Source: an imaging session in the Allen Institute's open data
# An inhibitory network in mouse visual cortex that is busiest when the screen is blank

A strong visual stimulus is usually expected to recruit inhibition in the visual cortex. In this mouse it mostly did the opposite. High-contrast drifting gratings turned down 71% of the recorded inhibitory neurons and turned up only 12%. When the gratings gave way to a plain grey screen, the majority came on within seconds and stayed on for six minutes.

The small driven group held a surprise of its own. A very faint grating moving in one particular direction excited it as much as gratings of sixteen times the contrast. Then, seven minutes before the end, the circuit all but stopped responding to gratings and shifted back toward its blank-screen state, as though the mouse had shut its eye.

## The cells and the experiment

Cortical inhibitory neurons fall into a few families. Parvalbumin (PV) cells inhibit the cell bodies of excitatory neurons. Somatostatin (SST) cells inhibit dendrites and most other interneurons. VIP cells mainly inhibit SST cells, and Lamp5 and Sncg cells make up most of the rest. Because these families inhibit one another, a stimulus that excites one can silence another.

In this five-month-old female mouse, the calcium indicator jGCaMP8s was targeted to all inhibitory neurons, with no label to tell the families apart. The recording followed 563 cell bodies in primary visual cortex about 11 times a second. They lay at eight depths from 40 to 314 µm, in a column 400 µm wide. Activity is given as ΔF/F, the percentage by which a cell's fluorescence exceeds its fitted baseline.

The mouse watched passively for 62 minutes. Gratings drifted in one of eight directions for two seconds, with one second of grey between them and an occasional blank trial. Two blocks varied contrast from 5% to 80% at a drift rate of 1 Hz. Two varied drift rate from 1 to 15 Hz at 80% contrast. Six minutes of grey divided the session in half. The mouse fidgeted on its wheel but never ran, and no pupil or eye record was available.

The logged stimulus times were 20 seconds early and have been realigned. The contrast, rate and direction of each trial were inferred from the order of numbered conditions, and the cells' responses support that order. Findings 1 to 6 come from the first 53 minutes.

## Gratings turn most interneurons down

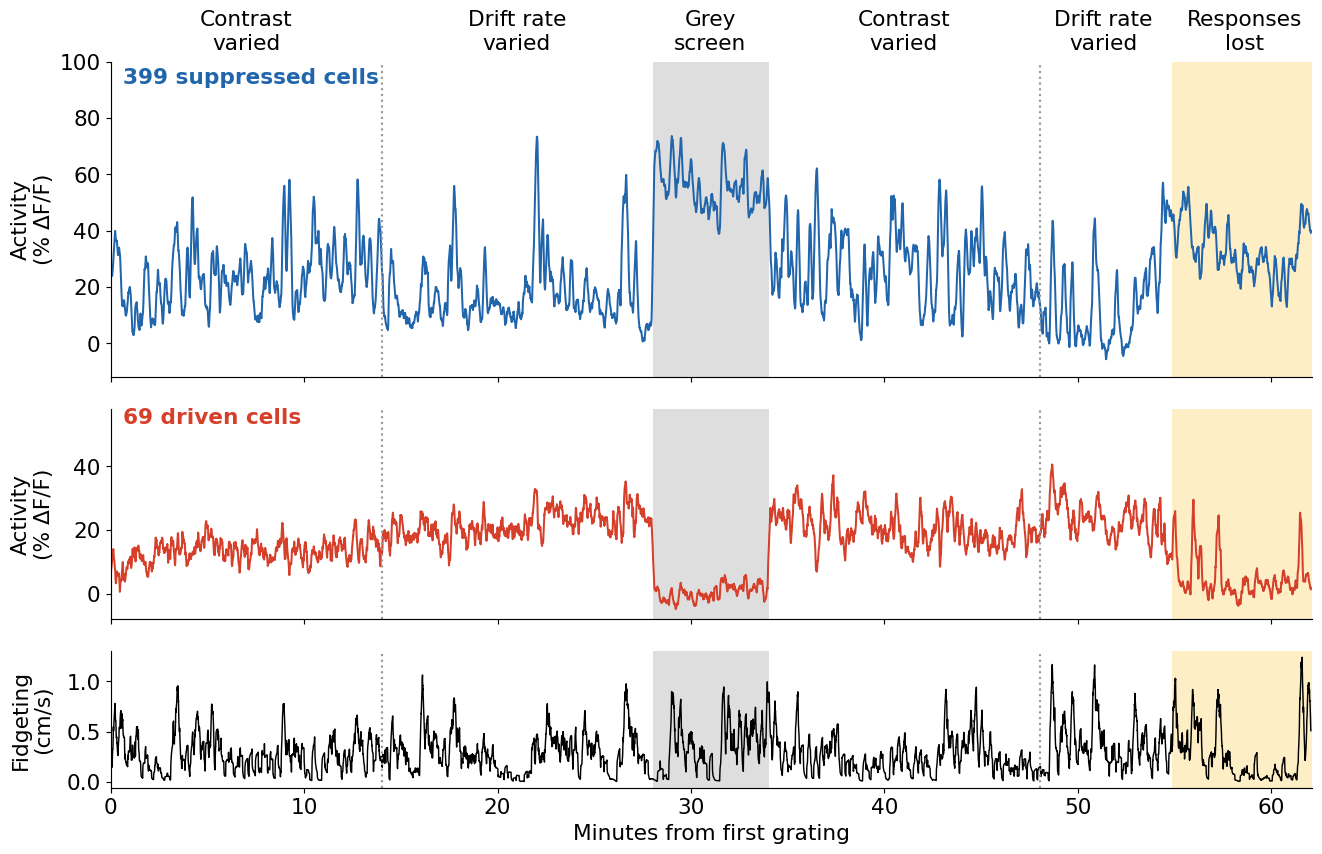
*Mean activity of the two groups of cells, and wheel movement, across the session. Gratings continued during the yellow period.*

**1. Suppression is the majority response at every depth.** Compared with blank trials, gratings of 80% contrast suppressed 399 cells and drove 69. The remaining 95 showed no clear net change. Suppressed cells made up between 55% and 82% of the cells at each depth. Driven cells were somewhat commoner at 200 µm and below (16%) than above (9%).

The long grey period, which played no part in sorting the cells, gave the same picture. The whole population averaged 44% ΔF/F on grey and 14% during the last second of a high-contrast grating. Three quarters of the cells were more active on grey than during such gratings both before and after it. This was more than a passing rebound, since the population stood at 48% in the first minute of grey and still at 41% in the sixth. The 20 seconds of grey that opened the session did not show this high state (11%), though the baseline is poorly defined so early.

Movement does not explain the difference. With the mouse at its stillest, the population averaged 40% on grey and 8% during gratings. Nor does the glow of surrounding axons and dendrites, because 62% of cells remained suppressed even with that glow subtracted in full. The sign of the response was the same in both halves of the session for 95% of cells.

Suppression of some interneurons is well known. Millman and colleagues (2020) found that high-contrast gratings suppress many VIP cells. Bugeon and colleagues (2022) found Sncg cells uniformly suppressed, but the other families predominantly excited. A suppressed majority extending to the deepest plane is hard to assign to VIP and Sncg cells alone.

Timing may account for part of the gap. Bugeon and colleagues showed gratings for only half a second. In the first half second of the response to a slow, high-contrast grating here, about 140 cells were suppressed and 95 driven relative to blank trials. Suppression thus began early but became clear in the majority only later. Preference matters too: 44% of cells exceeded their grey level for their own best grating of any contrast, and 28% for their best high-contrast one.

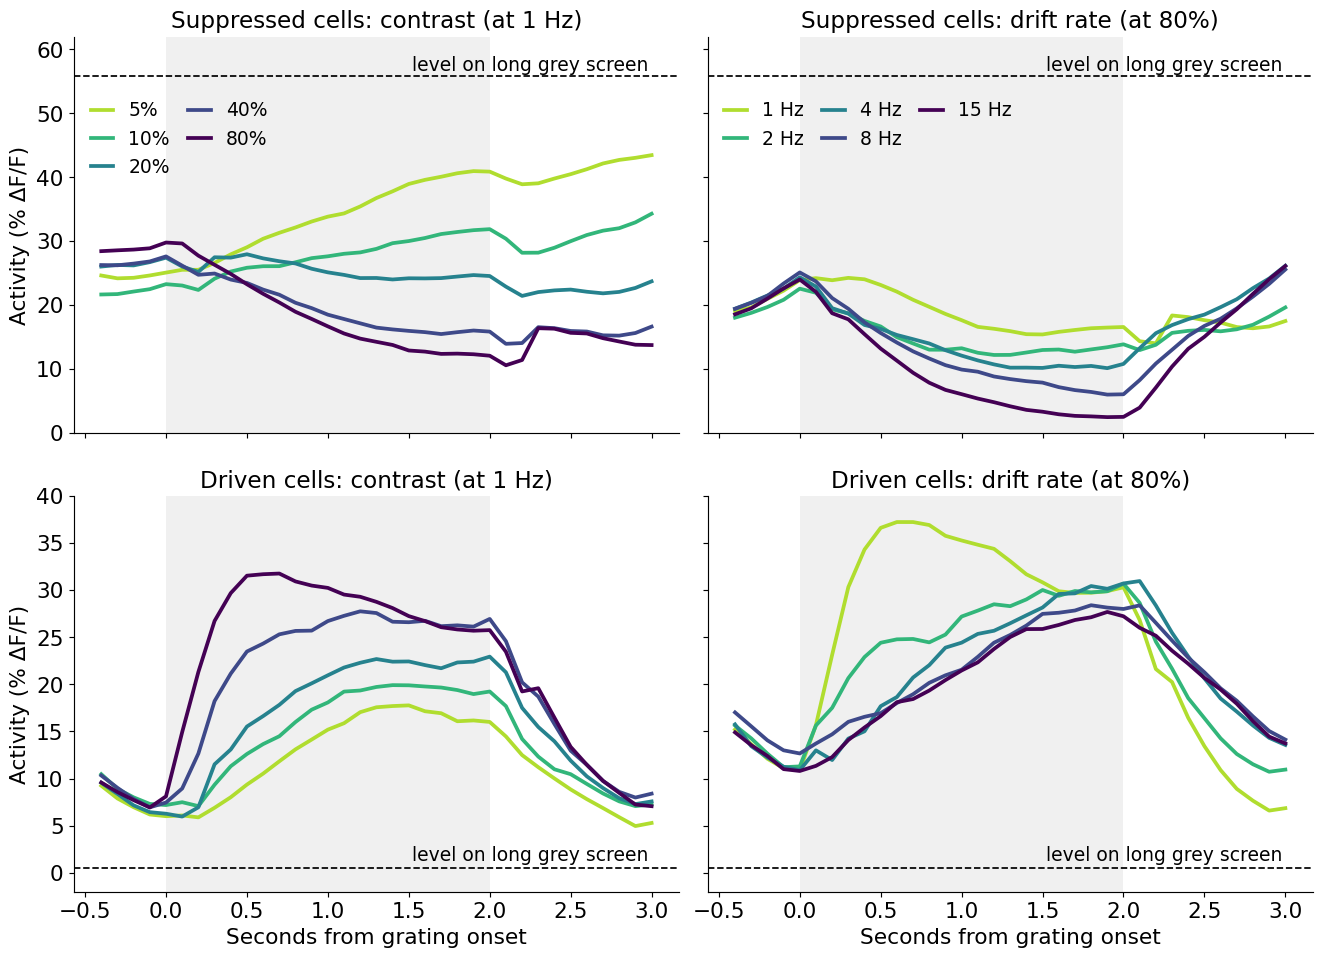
*Average time courses of the suppressed and driven cells. Shading marks the grating.*

**2. Stronger and faster gratings suppress more.** Population activity fell with every doubling of contrast. It was 34% ΔF/F at the lowest contrast, close to the 31% on neighbouring blank trials. It was 24% at the middle contrast and 15% at the highest. Activity declined significantly with contrast in 483 cells and rose in only 45. Just ten randomly chosen cells were enough to tell the lowest contrast from the highest on 91% of held-out trials.

Speed pushed the network down further, from 18% ΔF/F at 1 Hz to 7% at 15 Hz. The fastest gratings brought the suppressed cells almost to their baseline, with half of the fall complete in about half a second.

The driven cells changed mainly in their timing. At 1 Hz they reached half their peak in about 0.2 seconds, peaked at 0.6 seconds and then sagged. At 15 Hz they climbed slowly, took 0.8 seconds to reach half their peak, and ended at nearly the same level.

A possible mechanism is that a large, sustained grating withdraws excitation from the local network. Mouse visual cortex is known to operate as an inhibition-stabilized network, in which interneurons depend heavily on excitation from their neighbours (Sanzeni and colleagues, 2020). In such a network, whatever quiets the excitatory cells can lower inhibitory firing too. Excitatory cells were not recorded here, so this remains an interpretation.

**3. Suppression lingers after slow gratings but starts to lift at once after fast ones.** In the second after a 15 Hz grating ended, the suppressed cells climbed from 2.5% to 24% ΔF/F, still under half their level on the long grey screen. In the second after a 1 Hz grating they barely moved, from 16% to 17%. The cells thus ended up more active after the stimulus that had suppressed them more deeply.

Of the 399 suppressed cells, 340 recovered significantly more after the fast grating and 14 after the slow one. The difference was not simply a matter of having further to climb. On trials that ended at similarly low levels, recovery was 17 percentage points after fast gratings (4 to 15 Hz) and 3 points after slow ones. The quick rebound also shows that the indicator was fast enough to report a recovery.

The trace of a slow grating carried into later trials. Raising the current grating from the lowest contrast to the highest lowered the suppressed cells by 28 points. The same change in the previous grating lowered them by 14 points, in the one before that by about 5, and three gratings back by about 4. The network therefore reflected contrast over roughly the last ten seconds. One second of grey between stimuli did not return it to rest.

Adaptation over the hour was small by comparison. The driven cells' initial response to the same slow, high-contrast grating was 21% to 22% ΔF/F in all four blocks.

The source of the lingering suppression is a guess. A slow grating dwells long enough on each patch of retina to leave a patterned after-effect, whereas a fast one averages out. Slow synaptic inhibition within the cortex is another candidate.

## A small group carries the clearest direction signal

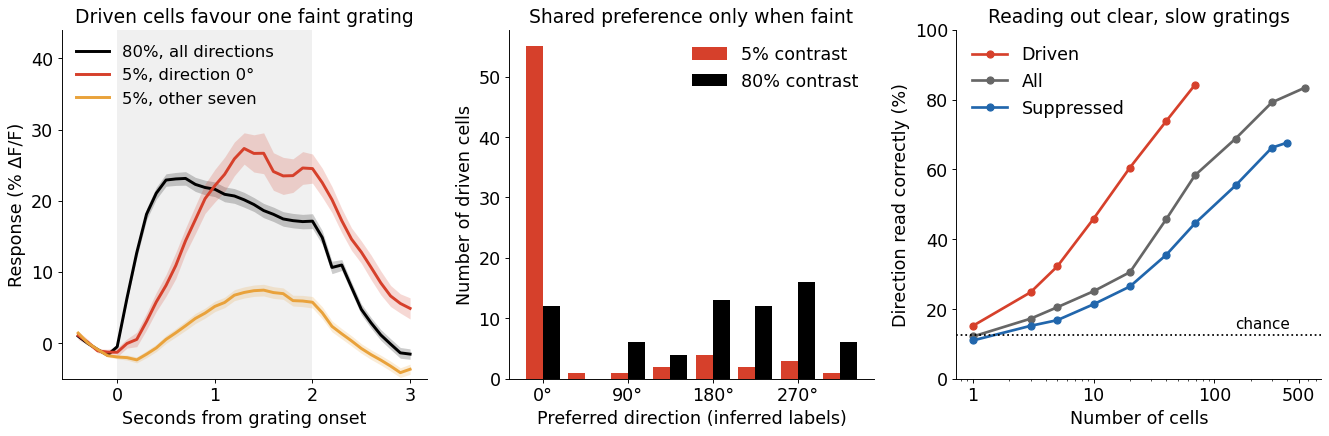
*Left: responses of the driven cells, with standard errors across trials. Middle: their preferred directions. Right: accuracy of reading direction from groups of different sizes.*

**4. At very low contrast, the driven cells agree on one direction.** At 80% contrast their preferences were scattered, and no direction claimed more than 16 of the 69 cells. At 5% contrast, 55 of the 69 preferred the same direction. None of 2,000 shuffles of the trials produced that much agreement.

This one faint grating raised the group by 21% ΔF/F, against 5% for the other seven directions at the same contrast. High-contrast gratings raised it by 20% on average. The faint response was slower, reaching half its peak in about 0.7 seconds instead of 0.2. This direction brought the group to about 29% ΔF/F at every contrast. The bias faded gradually as the other directions caught up, and was still about half its size at 20% contrast.

The result rests on 14 presentations, but it appeared in both halves of the session and was just as large on the seven with a still mouse. It was nearly absent from the tissue surrounding the cells. Nor does it follow from how the cells were chosen, since they were identified by their responses to high contrast.

The favoured direction is the first in the stimulus list, presumably 0°, which in the Allen Institute's convention is front-to-back motion. That is how the world moves past a mouse walking forward. Millman and colleagues reported a preference for faint front-to-back motion in VIP cells, though the response was weak unless the mouse ran. Here it appeared mainly in cells that high contrast excites. Only 41 of the 399 suppressed cells preferred that direction at 5% contrast, and about 15 did so clearly, as VIP cells would. As a group, the suppressed cells leaned the other way, staying about 5 points higher for the opposite direction during the contrast blocks.

The bias may therefore belong to an input that several cell types can receive. Direction-selective retinal cells are known to contribute a preference for front-to-back motion to the upper layers of visual cortex (Rasmussen and colleagues, 2020). One guess is that this pathway is sensitive enough to dominate when other inputs are near threshold. Eye movements evoked by that direction cannot be excluded.

**5. The driven eighth of the population reports direction as well as the whole.** For gratings of 40% to 80% contrast drifting at 1 or 2 Hz, the 69 driven cells identified which of eight directions was shown on 84% of held-out trials. Chance is 12.5%. All 563 cells together gave 83%, and the 399 suppressed cells gave 68%. Twenty driven cells (61%) did as well as 69 cells drawn at random (58%).

The suppressed cells thus carry substantial information about direction, but it is spread thinly, whereas almost any handful of cells reports contrast. Interneurons are generally thought to inherit their tuning by pooling nearby excitatory cells. The driven cells may draw on a more selective pool, or their strong responses may simply stand further above the network's shared fluctuations.

## Movement, and the loss of visual responses

**6. Small twitches reach most of the network.** The wheel advanced little more than a metre in the whole hour, but the mouse jerked it in 366 separate twitches. During the grating blocks, a twitch briefly excited 433 cells (77%, or 56% with the surrounding glow subtracted in full) and lowered 24. The burst peaked about 0.15 seconds after the wheel began to move. It measured about 4% ΔF/F in the upper four planes and 6% to 12% in the lower four.

The two groups differed in how much the screen mattered. Suppressed cells gained about 5 points from a twitch during grating blocks and 3 to 4 on grey. Driven cells gained 9 points during grating blocks but only 3 on grey, even though the 31 twitches on grey were larger. Brain motion may contribute to such fast signals, but it would not readily explain this dependence on the stimulus.

Longer spells of restlessness partly relieved the suppression. During high-contrast gratings the population stood at 22% ΔF/F when the mouse was most restless and 8% when it was stillest.

A similar split is known from running mice. VIP and PV cells respond to locomotion even in darkness, whereas SST cells largely need visual stimulation to do so (Pakan and colleagues, 2016). Arousal could amplify the driven cells' visual input in the same way. Alternatively, a twitch may come with an eye movement that jolts the grating across the retina.

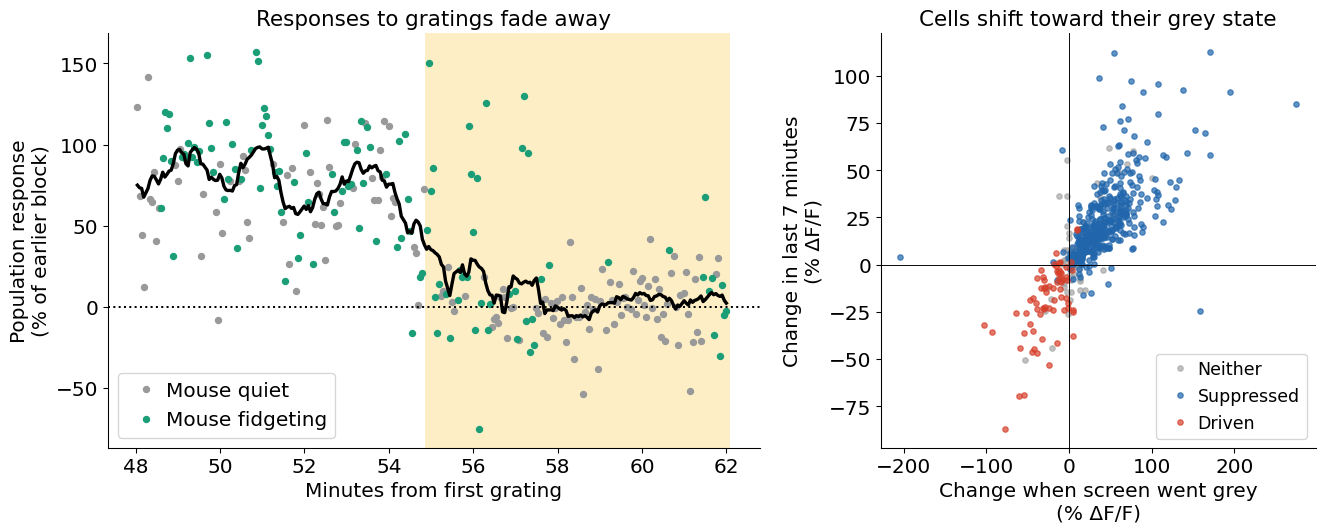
*Left: strength of the population's usual response pattern on each trial of the last block, with a running mean. Right: each cell's late change in activity against its change when the screen went grey.*

**7. In the last seven minutes the circuit behaved as if it could hardly see.** Around minute 55, the population's response to gratings fell from 79% to 9% of its strength in the earlier drift-rate block. The accuracy of reading out direction dropped from 70% to 17%, no longer reliably above chance. This was not a slip of the clock, as the cells also lost the three-second rhythm of the stimulus.

The cells did not fall silent. Instead, 96% of the suppressed cells became more active and 90% of the driven cells became less active. Cell by cell, the change resembled the one caused by the real grey screen, with a rank correlation of 0.82, at about half the size. Loss of focus would be unlikely to reproduce that pattern.

Responses returned in brief flashes while the mouse fidgeted, mostly in the first three minutes of this period. They averaged 26% of normal strength on restless trials and about zero on still ones. Earlier in the same block, stillness had left 69% of the response intact, so ordinary quiet does not explain the loss. On all 15 trials when the driven cells lit up, the population reported the scheduled grating's orientation, which makes a display fault unlikely.

The likeliest guess is that the eyelid closed or the eye became covered, clearing briefly with movement. Without an eye record, a sleep-like state cannot be ruled out. If the eye was covered, the episode repeats the main result by another route. When patterned input stopped having an effect, most of these interneurons became more active.

## What holds the majority down?

The simplest story is that the driven cells are SST cells and that they inhibit everyone else. SST cells are known to respond well to large, high-contrast gratings and to inhibit the other families. The driven cells fit that description in their contrast response, their greater share at depth and their stimulus-dependent response to movement, although a quarter lay in the top 80 µm, where SST cells are rare. The two groups also switched in opposite directions at both ends of the long grey period.

Two observations suggest that this story is incomplete. Fast gratings suppressed the majority most deeply, yet excited the driven group more slowly and less than half as much over the two seconds. And suppression persisted after slow gratings while the driven cells were already falling quiet. Direct inhibition may well contribute, but a loss of excitation, or inhibition from cells outside the imaged layers, is probably needed too.

Fluctuations across repeats of the same grating do not settle the matter. The two groups rose and fell together, with a correlation of 0.37, but this fell to 0.08 when the mouse was still. With the surrounding glow also subtracted in full it became about −0.3, the sign expected if one group inhibits the other.

These are measurements from one session in one mouse that never ran, and a running animal might show a different balance. Cells that are active on grey are bright and easy to find, which may inflate their share. Two thirds of the cells also brightened or dimmed more than 1.3-fold over the hour, probably through slow drift of the focal plane. Among the 96 steadiest cells, 59% were suppressed and 26% driven, so the exact proportions are less certain than the majority itself. In this patch of cortex, a grey screen was a state of high inhibitory activity, and sustained gratings lowered it in most cells while recruiting a small, informative minority.

